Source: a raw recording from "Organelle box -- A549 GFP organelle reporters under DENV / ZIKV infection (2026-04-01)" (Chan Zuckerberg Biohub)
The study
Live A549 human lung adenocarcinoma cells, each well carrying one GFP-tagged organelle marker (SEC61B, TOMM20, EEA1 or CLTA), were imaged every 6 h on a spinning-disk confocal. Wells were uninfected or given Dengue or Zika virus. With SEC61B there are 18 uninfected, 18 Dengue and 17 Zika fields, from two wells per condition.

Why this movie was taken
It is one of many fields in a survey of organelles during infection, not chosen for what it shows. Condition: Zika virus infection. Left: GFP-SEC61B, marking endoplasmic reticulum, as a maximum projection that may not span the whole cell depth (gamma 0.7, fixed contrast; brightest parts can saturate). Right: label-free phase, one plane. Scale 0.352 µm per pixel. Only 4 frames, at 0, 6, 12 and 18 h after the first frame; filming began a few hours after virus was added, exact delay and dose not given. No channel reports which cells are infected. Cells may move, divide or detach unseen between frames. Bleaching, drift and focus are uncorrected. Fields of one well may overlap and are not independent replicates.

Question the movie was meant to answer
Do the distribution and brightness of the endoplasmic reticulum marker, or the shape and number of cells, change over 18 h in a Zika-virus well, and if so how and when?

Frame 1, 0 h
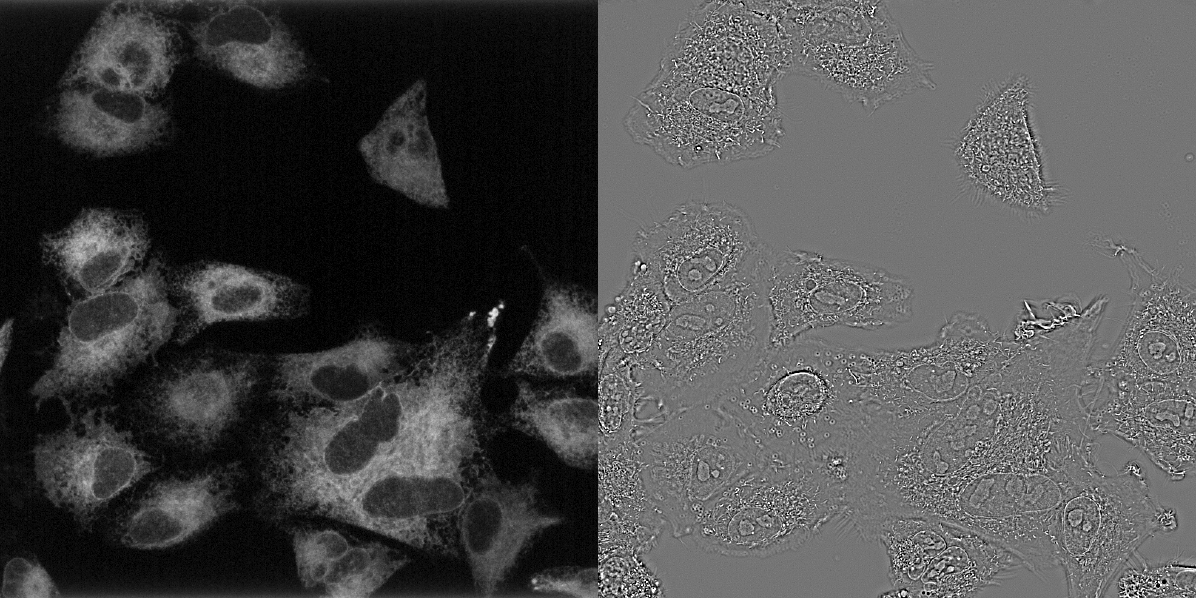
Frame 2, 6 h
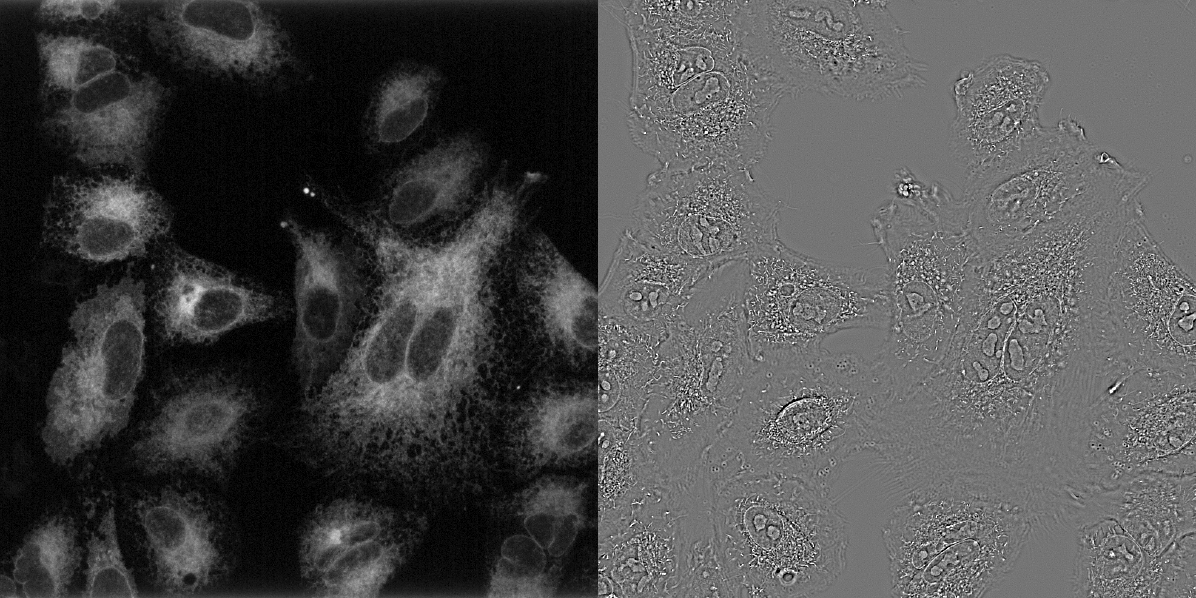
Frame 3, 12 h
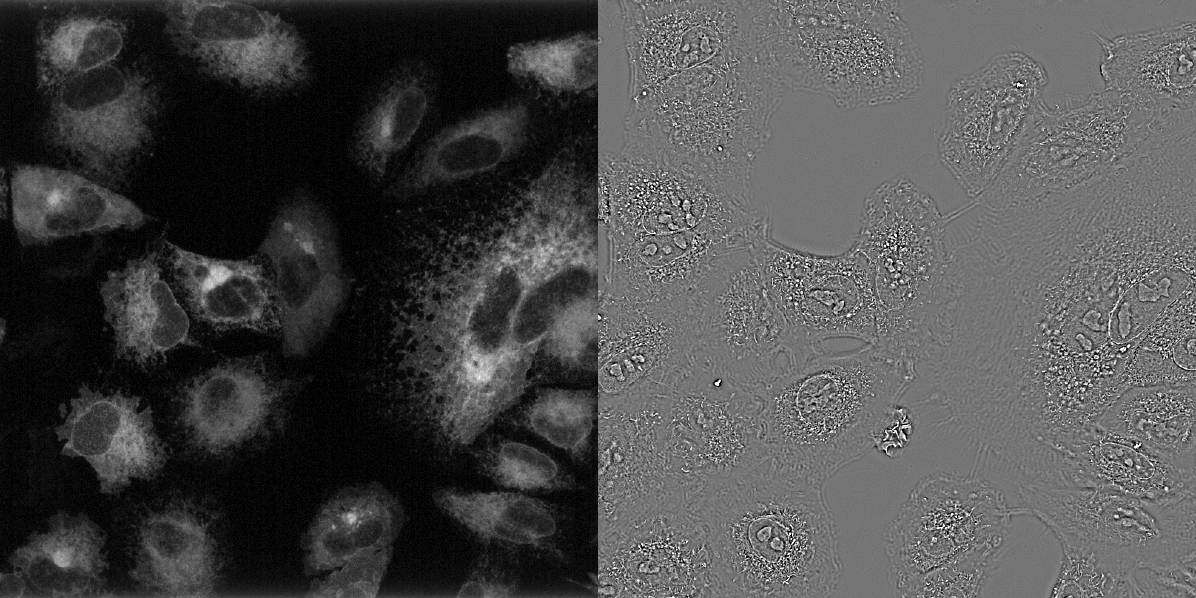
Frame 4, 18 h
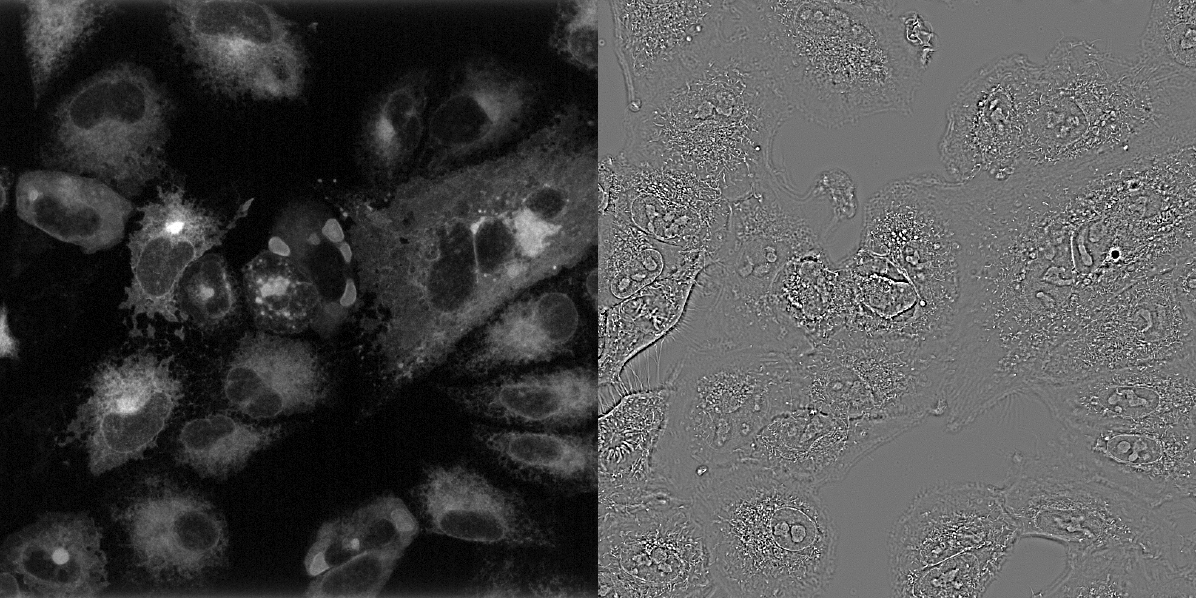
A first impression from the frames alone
SEC61B appears to partition into bright-rimmed bodies while the rest of the cell and the nuclear rim stay weak. Seen: at 12 h the cell has dim, smooth SEC61B and a small focus. At 18 h it holds several discrete rounded or crescent bodies around a very dark nuclear area, little signal between them, and no clear continuous nuclear-envelope rim. Several bodies look brighter at the edge than inside. Inference: tagged membrane has probably been drawn from the general ER and nuclear envelope into separate domains. A bright edge suggests a shell or stacked membrane more than a solid protein aggregate. The notes list the bodies, but not the rim or the apparent depletion elsewhere.

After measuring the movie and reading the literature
ER marker gathers into rimmed bodies near nucleus
In a few cells from two Zika-virus wells, a marker of the endoplasmic reticulum appears by 18 h in smooth, bright bodies near the nucleus, some brighter at the edge; none was clearly seen in the two uninfected fields or one Dengue field opened, and what they are is untested.

The decisive tests, profiles in raw z-slices, integrated z signal and an infection marker, cannot be run on these files. What follows is what the projection shows.

At 18 h a dim, spread cell beside the giant cell carries four large, smooth, unsaturated SEC61B bodies, three of them at a dark nuclear area and one standing apart, against a neighbour. Three of four are brighter at the edge: 0.343 against 0.261, 0.256 against 0.207, and about 0.27 against 0.22, gamma undone; the fourth is not. One bright blob next door has no edge overshoot, which argues against sharpening.

The bodies hold about 48% of the cell's projected brightness, or 38% without the body at the neighbour, and the cytoplasm outside them is dimmer than the 12 h average. This is compatible with redistribution but does not prove it: a maximum projection does not conserve signal, the outline is hand-drawn and a neighbour overlaps. The nuclear rim is faint rather than lost: 1.27 at 6 h, 1.04-1.09 at 12 h, before any body, and 1.11 at 18 h, with control nuclei at 1.09-1.29 and one at 0.93.

Similar bodies occur by eye in 3 of 3 Zika fields, from both wells, and clearly in 0 of 2 uninfected and 0 of 1 Dengue fields. Three cells could be followed back to a net-like ER at 6 h. The order is loose: one already had a focus at 6 h. Diffuse cells without bodies are common, in the Dengue field and here. A strict detector gave five hits, all at 18 h in Zika wells, but its cut-off was chosen afterwards, one hit lies over a rounded granular object, and it missed the second main-field cell. No cell denominator was counted, and one Dengue field cannot establish specificity.

The identity of the bodies is inferred. The core is 0.7-0.8 as bright as the rim; simulated empty shells mostly give 0.3-0.6, at most 0.68, and a uniform solid 1.0, under an assumed point-spread function. ER or nuclear-envelope compartments with membrane inside fit best, and stacked ER is a close rival; phase does not decide. The reader's shell-or-stack inference is reasonable but unproven.

The nearest opened work shows Zika gathering about half the ER near the nucleus (PMC10754076). Others show a Sec61β crescent, ER dilatation and vacuoles and Sec61β in stress whorls. Separate rimmed bodies were not in the passages read, but the primary vacuolization paper could not be opened. This is most likely a live view of known late ER damage.

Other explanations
1. Stacked or whorled ER (OSER-like, or stress whorls), about 30%. For: Sec61β enters ER-stress whorls (PMC8026990); bright interior. Against: very large size; tag-driven stacks should also appear in controls, and were not seen in the two opened. Phase does not decide: SD in bodies 28-36 is like cell-free background (30) and above flat cytoplasm (22).
2. Virus replication compartment / convoluted membrane, about 12%. For: Zika gathers about 50% of ER near the nucleus (PMC10754076). Against: the ordinary juxtanuclear foci here, in Zika and Dengue, are irregular, and in the followed cells precede the separate bodies.
3. Solid aggregate of tagged protein, about 5%: predicts no edge maximum; body B fits it.
4. Projection or display artefact, about 3%: unsaturated and no overshoot on one control blob, but objects above or below the cell could be projected onto it.
Trigger (separate question): general cell death or ER vesiculation not specific to Zika, about 40%. For: rounded speckled neighbour, and one hit over a rounded object in ZIKV2_6. Only one Dengue field was opened, so specificity is untested.

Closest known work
Nearest opened: PMC10754076 (passages): live SIM of an ER marker in Zika-infected cells; ER clusters grow, merge and gather about 50% of ER near the nucleus. Left as new: several smooth, separate, often bright-rimmed bodies; not described in the passages read.
PMC7708840 (passages): Sec61β-GFP and Zika, 48 h, U87; one dense perinuclear crescent, fixed cells.
PMC8026990 (passages): Sec61β-containing ER-stress whorls in NRK cells, thapsigargin, not virus.
PMC7508361 (passages) and PMC9555206 (passages): Zika causes ER dilatation or ER-derived vacuoles and paraptosis-like death; other cells, EM, no live ER-marker sequence in passages read.
PMC5470047 (Monel 2017, primary Zika vacuolization report): could not be opened, so it may already show this.
PMC8435300 and PMC7697661: abstracts only; deranged ER, and vacuoles, in Zika-infected cells.

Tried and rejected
Saturation: rejected. Sharpening overshoot: not seen on the one control blob tested. First masks merged bodies B and C; split with a higher threshold. First nuclear-rim value at 18 h (1.20) was contaminated by bodies; body-free rays gave 1.11. Cytoplasmic texture as a test of network loss: target boxes 0.097-0.138 at 12 h against 0.132-0.262 in references of similar brightness; right direction but overlapping, few and unmatched boxes, so network loss rests on the images. Loose detector also hits perinuclear blobs, tips and debris, with 4 hits in uninfected fields and 8 in Dengue; the strict cut-off was set afterwards. Phase gave no outline of the bodies. Not run: z-slice profiles, integrated z signal, infection marker, blinded counts with a cell denominator. Not opened: DENV2_0, DENV1_2, uninfected1_0; ZIKV1_2 lacks GFP.

